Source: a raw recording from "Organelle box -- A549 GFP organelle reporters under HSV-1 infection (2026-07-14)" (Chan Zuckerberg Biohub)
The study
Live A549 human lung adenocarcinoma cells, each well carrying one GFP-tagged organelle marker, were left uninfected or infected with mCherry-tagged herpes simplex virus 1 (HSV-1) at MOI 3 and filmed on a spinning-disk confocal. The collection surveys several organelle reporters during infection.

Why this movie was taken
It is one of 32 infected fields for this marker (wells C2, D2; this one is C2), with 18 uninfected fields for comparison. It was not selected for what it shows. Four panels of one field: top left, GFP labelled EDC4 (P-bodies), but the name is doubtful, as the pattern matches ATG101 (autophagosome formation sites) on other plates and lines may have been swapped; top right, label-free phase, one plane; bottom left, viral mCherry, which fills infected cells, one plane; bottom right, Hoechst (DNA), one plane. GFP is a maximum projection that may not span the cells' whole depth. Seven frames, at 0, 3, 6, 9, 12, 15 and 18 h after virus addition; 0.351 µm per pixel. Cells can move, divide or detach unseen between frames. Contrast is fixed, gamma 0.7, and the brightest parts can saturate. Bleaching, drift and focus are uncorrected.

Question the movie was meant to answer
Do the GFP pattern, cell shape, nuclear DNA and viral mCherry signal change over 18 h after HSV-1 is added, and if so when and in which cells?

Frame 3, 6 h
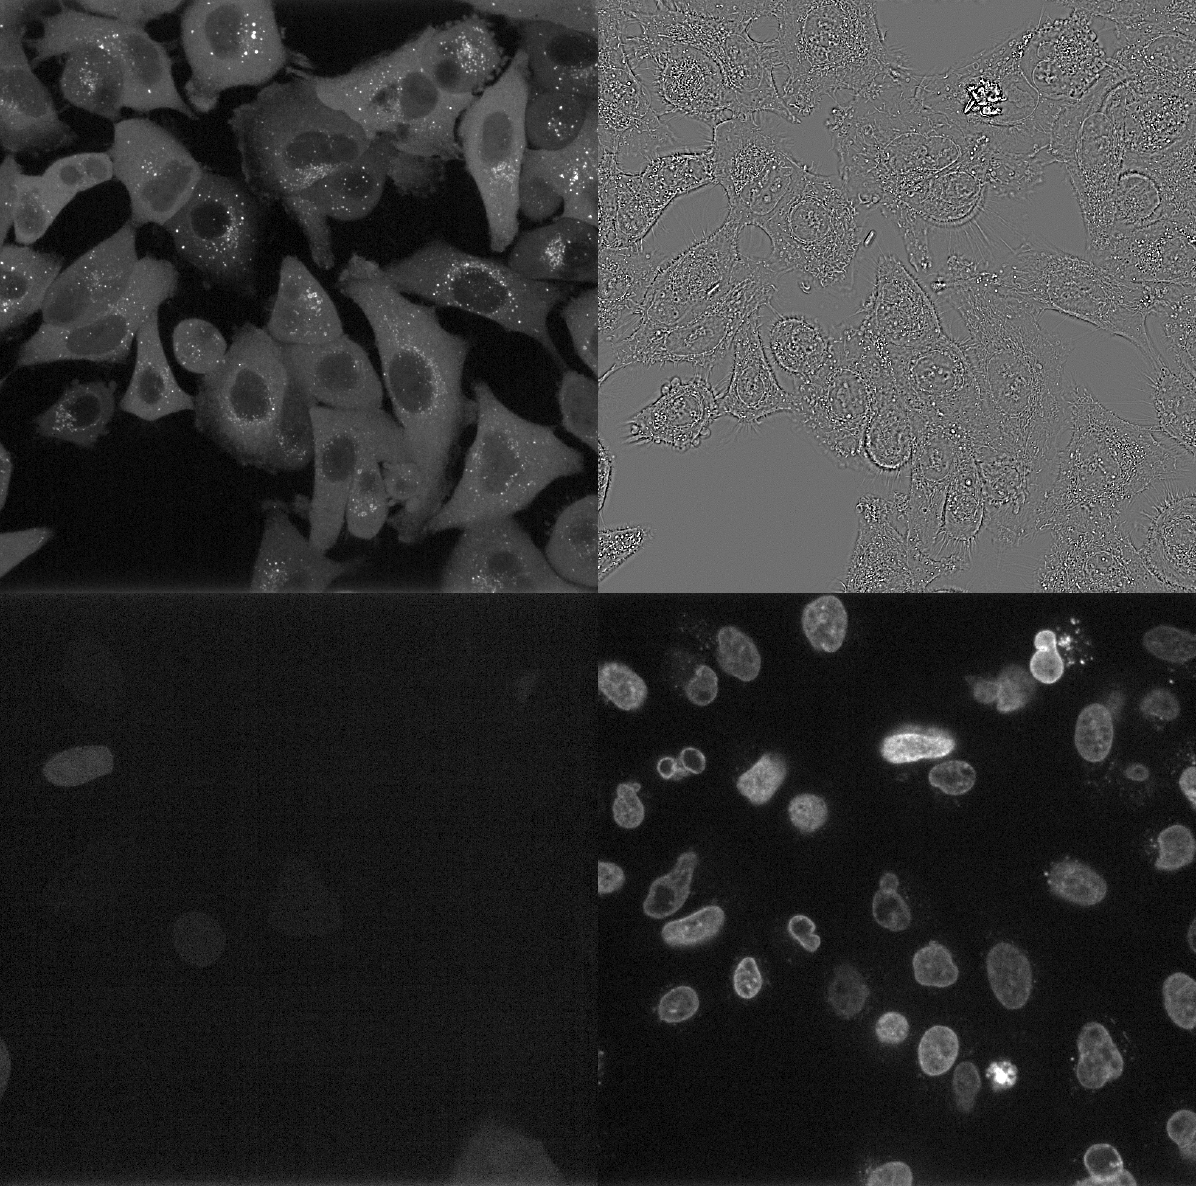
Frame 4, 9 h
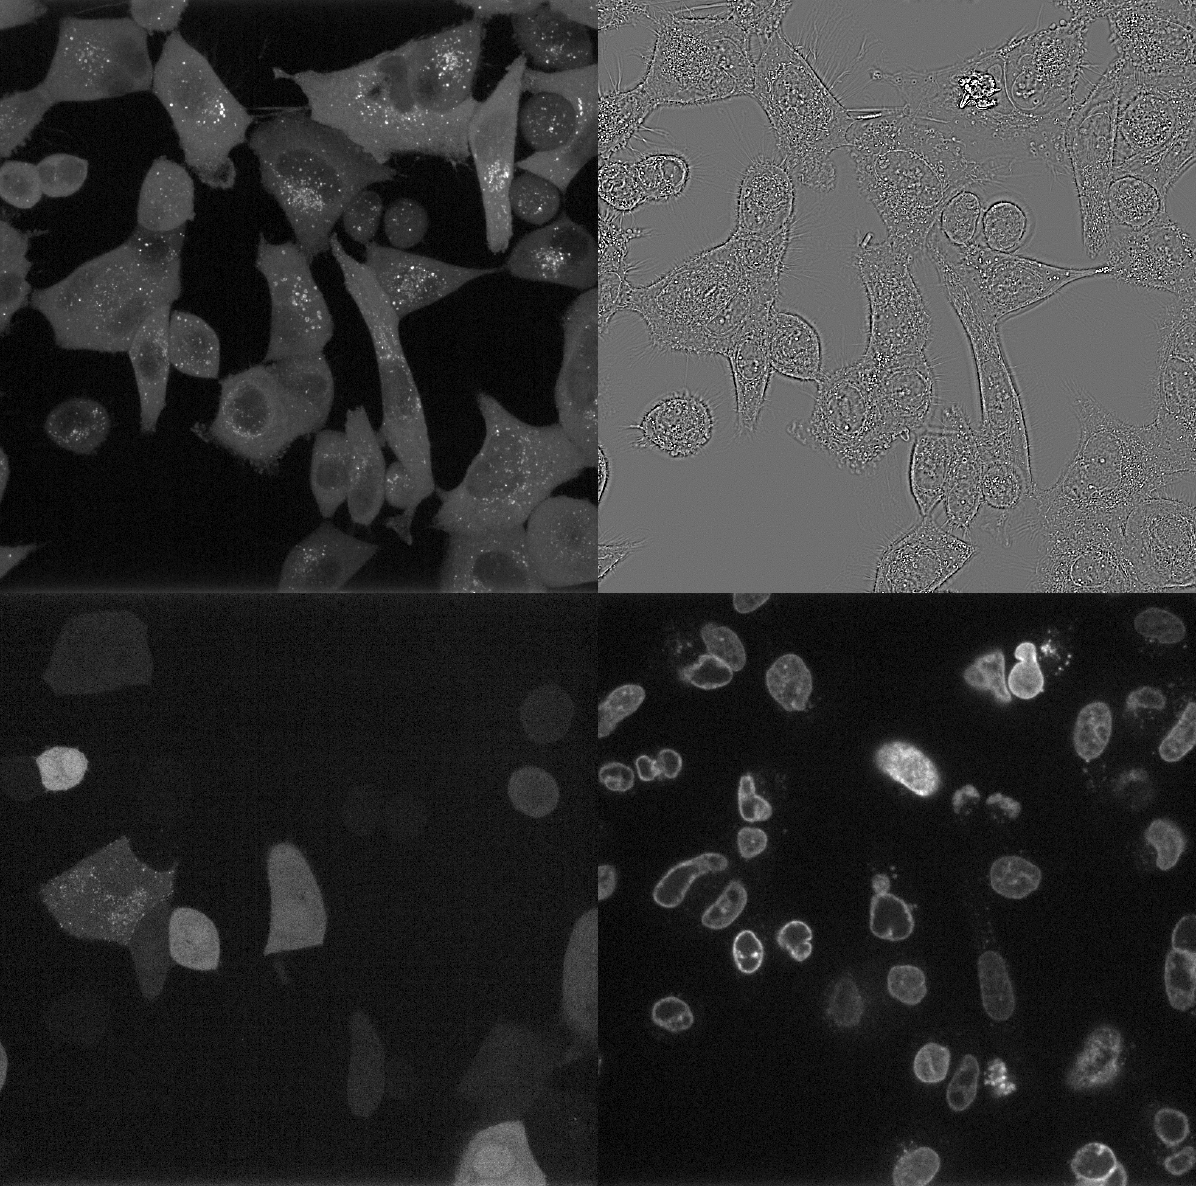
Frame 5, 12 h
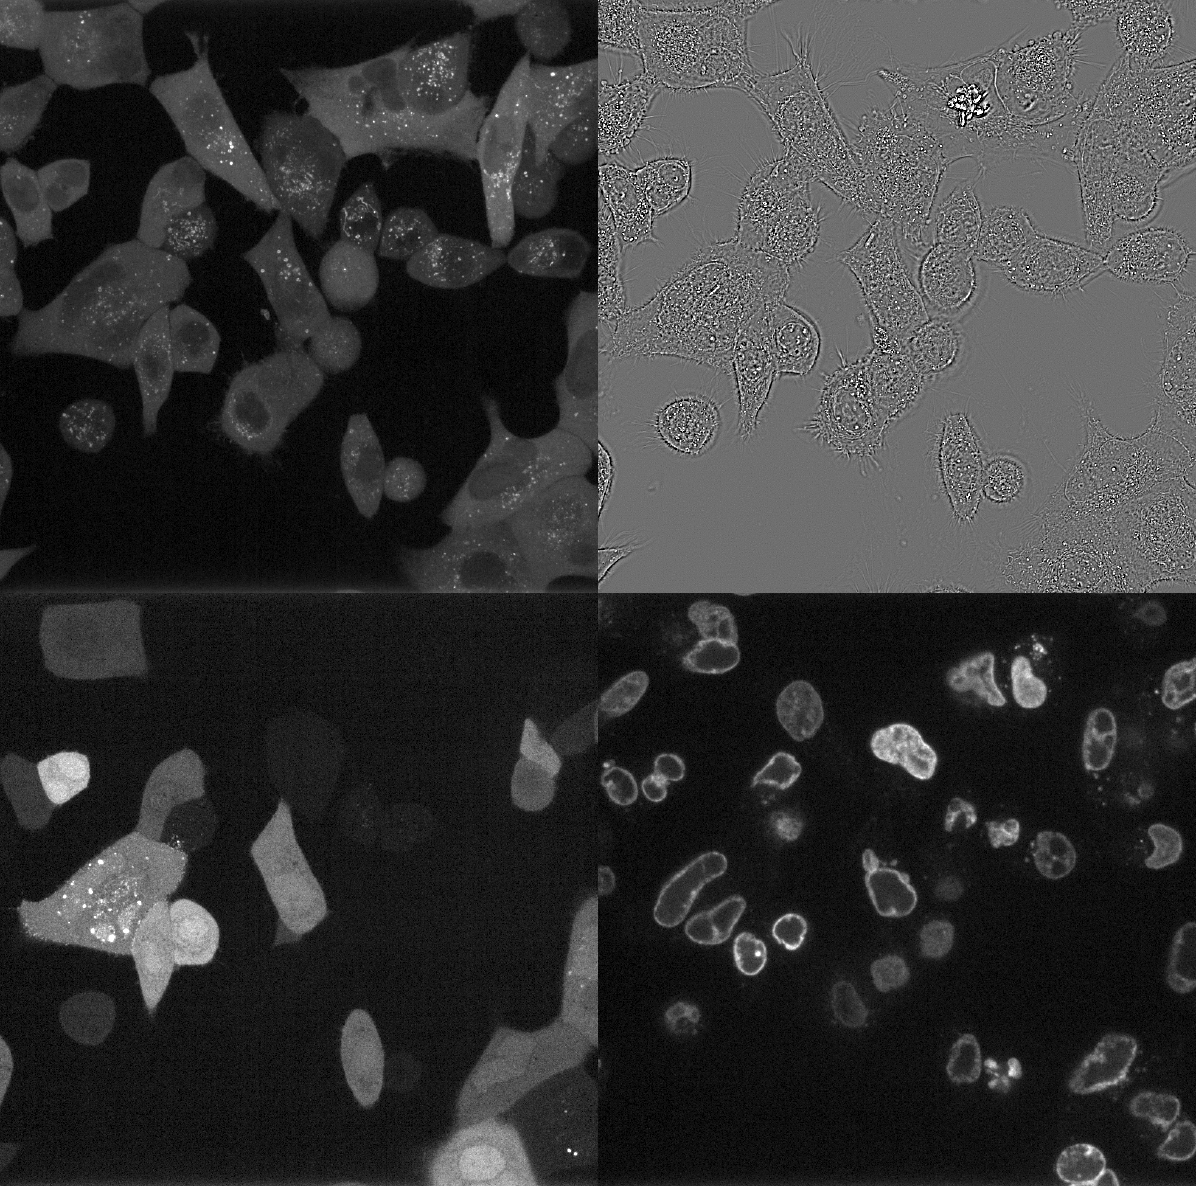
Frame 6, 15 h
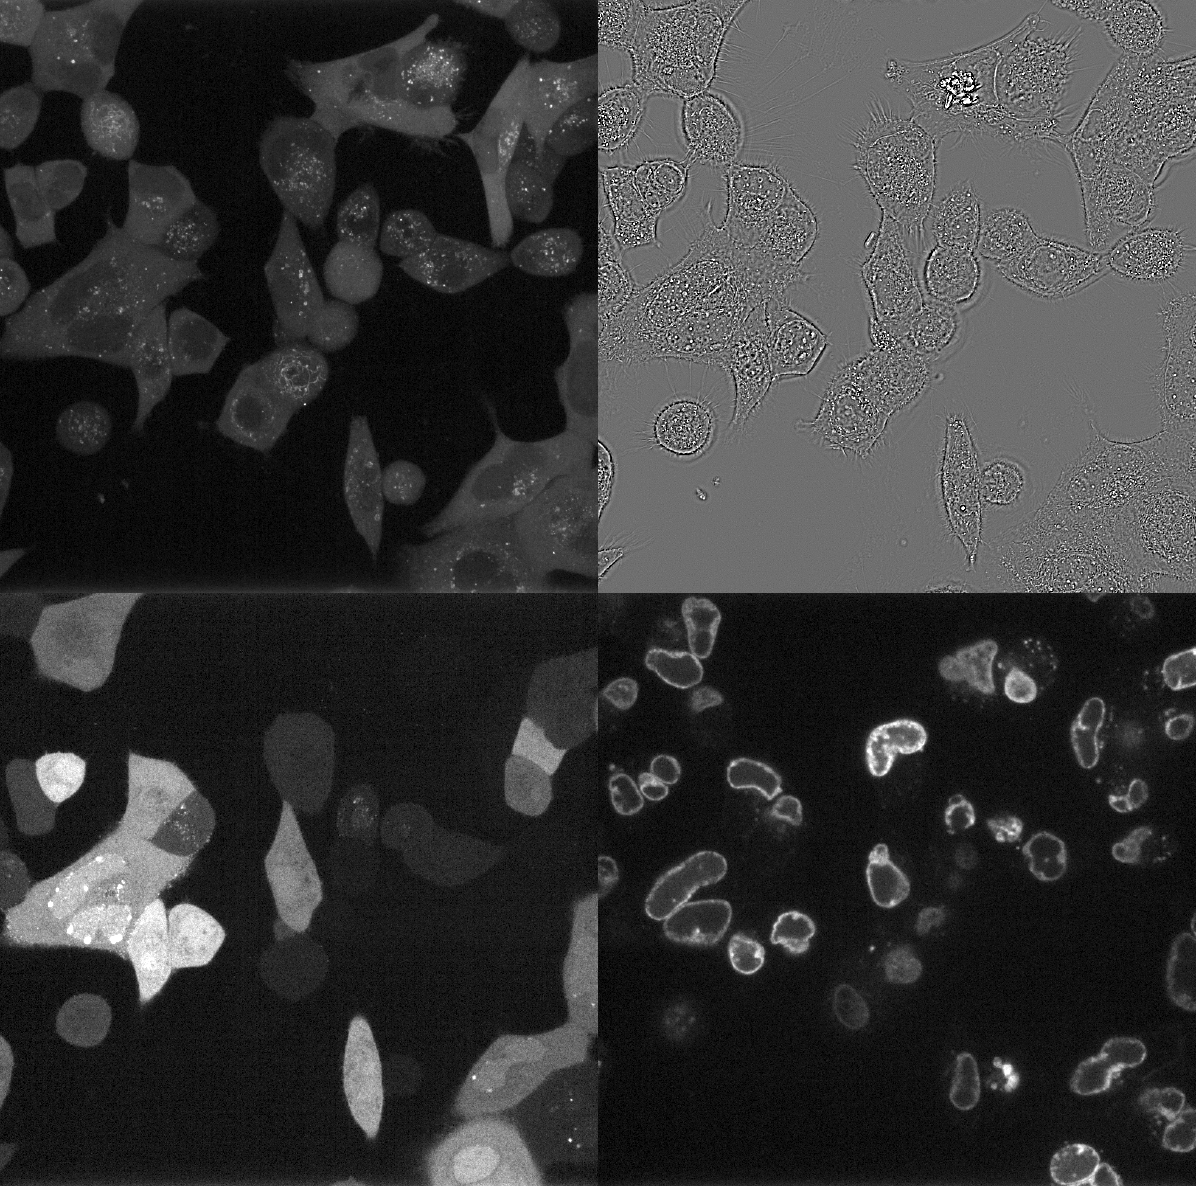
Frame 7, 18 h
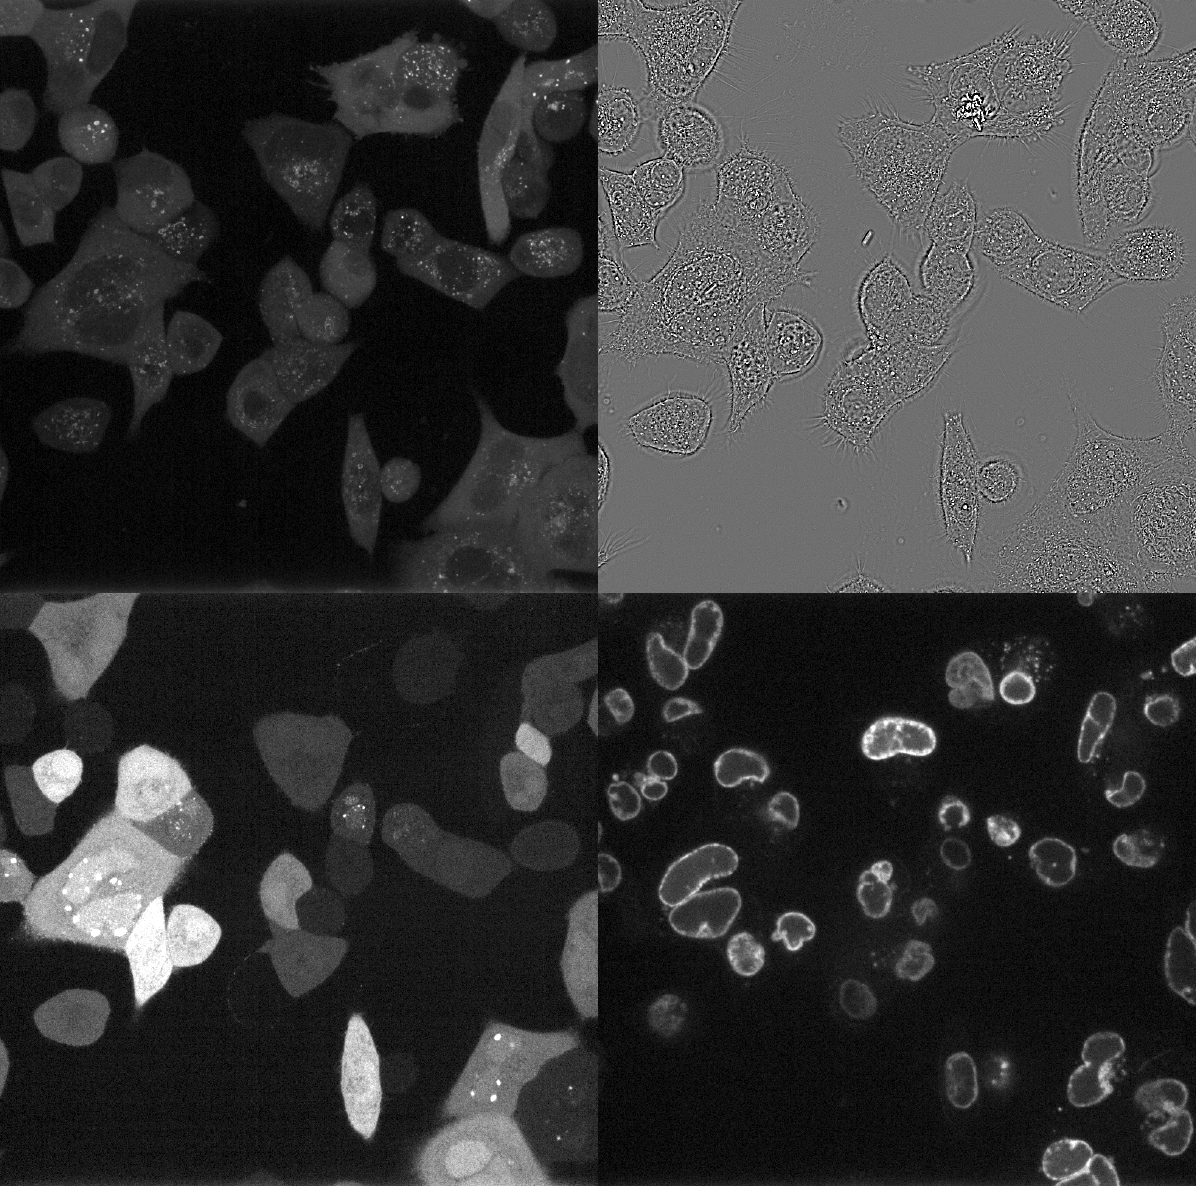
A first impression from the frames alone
MCherry bodies in the one fused cell coarsen from fine puncta to large bodies bordering both nuclei. In the frames, one outline with continuous mCherry and GFP encloses two nuclei at 9 h, where a boundary was noted at 6 h. Fine mCherry puncta are scattered through it at 9 h. They are fewer and larger at 12 h, and at 15 and 18 h large bodies follow the edges of both hollow nuclei. Some equally bright single cells have none. Some fluorescent capsid fusions are known to aggregate in infected nuclei, but the tagged protein is not stated here. Inference: the bodies are coalescing viral assemblies at or inside the nuclear periphery. Lysosomes holding mCherry remain possible.

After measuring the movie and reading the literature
Viral red bodies grow inside infected cell nuclei
In a minority of herpes-infected lung cells the virus's red label gathers into a few large bodies lying mostly inside the nucleus, in cells with one nucleus as well as in one fused cell; this probably shows clumping or assembly of a tagged viral protein, which was not tested.

The decisive test of the first reader's main word, 'coarsen', failed: puncta copied from 9 h into later frames could not be detected against the brighter diffuse signal. Fewer fine puncta later therefore says nothing about merging. What remains is growth of a few large bodies.

Two neighbouring A549 cells appear to fuse between 6 and 9 h. Phase and GFP show a boundary at 3 and 6 h that is absent at 9 h, and viral mCherry at 6 h is clearly raised in the upper nucleus and barely in the lower. In this one cell, median body area rises from 0.55 to 3.8 µm2 between 9 and 18 h. Of the large bodies, 68-85% are centred inside the Hoechst outline; 15-32% are not. Rim position is absent at 9 h (12% within 1.5 µm, 31% expected by area) and present at 18 h (69%, 25% expected; 13 bodies). The bodies do not follow GFP. Total body area peaks at 12 h, and late measures are clipped by saturation in up to 5.5% of pixels. Hoechst and mCherry are single planes, so bodies above or below a nucleus could be counted as inside; projection affects only GFP.

The bodies are not peculiar to the fused cell. At the last frame a detector that finds the target cell gives at least two bodies in 16 of 86 mCherry-bearing nuclear objects across three fields, with known false positives and a known miss. They recur in both independent fields, both from well D2, including a mononucleate cell that passes from diffuse signal to enlarging nuclear bodies. C_2_15 shows the same cell and is no replicate. The uninfected movie has almost no mCherry and so is a weak control.

The best explanation, untested, is nuclear assembly or aggregation of an mCherry-tagged viral protein. Speckles and a filled compartment inside nuclei of a D_2_9 binucleate cell favour it over vesicles. Against it, the tag is unnamed, the record says mCherry fills cells, and most infected cells have no detected bodies. Free mCherry in replication compartments remains possible. Strain identity, z-stacks with lamin and LAMP1, minutes-scale imaging and EM could not be had here.

This is ordinary in kind. PMC3432071, which I opened, reports late nuclear aggregates of fluorescent VP26 in HSV-1 infection, depending on tag and cell type. Live multi-colour papers likely to show their growth could not be opened. Different timing of two nuclei in one cytoplasm might be new, but rests on one cell, with a focus difference between its nuclei.

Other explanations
1) Lysosomes or autophagic vesicles holding mCherry: about 10-15% for the large bodies, higher for puncta between the nuclei. For: 15-32% outside nuclei, no z-stack, no LAMP1. Against: 68-85% inside the outline, no GFP correlation. 2) Free mCherry concentrated in replication compartments or condensates: about 25%. For: diffuse filling of most cells and the large filled compartment in D_2_9. Against: compact bright bodies, particles at cell edges. 3) Saturation or display artefact: excluded as the origin (no saturated pixels at 9 h), but it inflates or clips late sizes. 4) Fusion causes the bodies: not supported, as mononucleate cells have them; enrichment in fused cells was not tested. 5) Separate growth of a few bodies rather than merging: equally compatible.

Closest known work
PMC3432071 (opened), the nearest: HSV-1 with fluorescent VP26 forms nuclear aggregates containing VP26, VP5, VP22a, pUL17 and pUL25; even mRFP-VP26 forms them late; propensity depends on tag, cell type and stage; compared with assemblons, seen from 6 h and prominent at 16 h. Same: bodies in infected nuclei, late growth. Differs: known tag, other cells; no A549 fused cell followed over time in the passages read. PMC2913958 (opened in part): capsid aggregation near or in the nucleus with a VP26 mutant or CTMP-7 loss; not live mCherry. PMC8123221 (abstract only): liquid-like ICP4 replication compartments. PMC8673650 (abstract only): capsids and marginalised chromatin. PMC2346754 and PMC2395178 (live multi-colour HSV-1) could not be opened and are the likeliest to show the time course. Left as new: at most the timing of two nuclei within one cell, not searched.

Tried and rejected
First per-nucleus census: rejected, missed the target cell and passed 8 control nuclei as mCherry-positive. Its 'bright half / dim half' split (5/76 and 3/74) is therefore not used. Second census used only as a rough count, errors stated. GFP level either side of the boundary from small patches: inconclusive, sign changed between frames. Coalescence from falling puncta number: rejected by the injection test. C_2_15 as a replicate: rejected, same cell. Some crops in a check missed their cells and were not used.

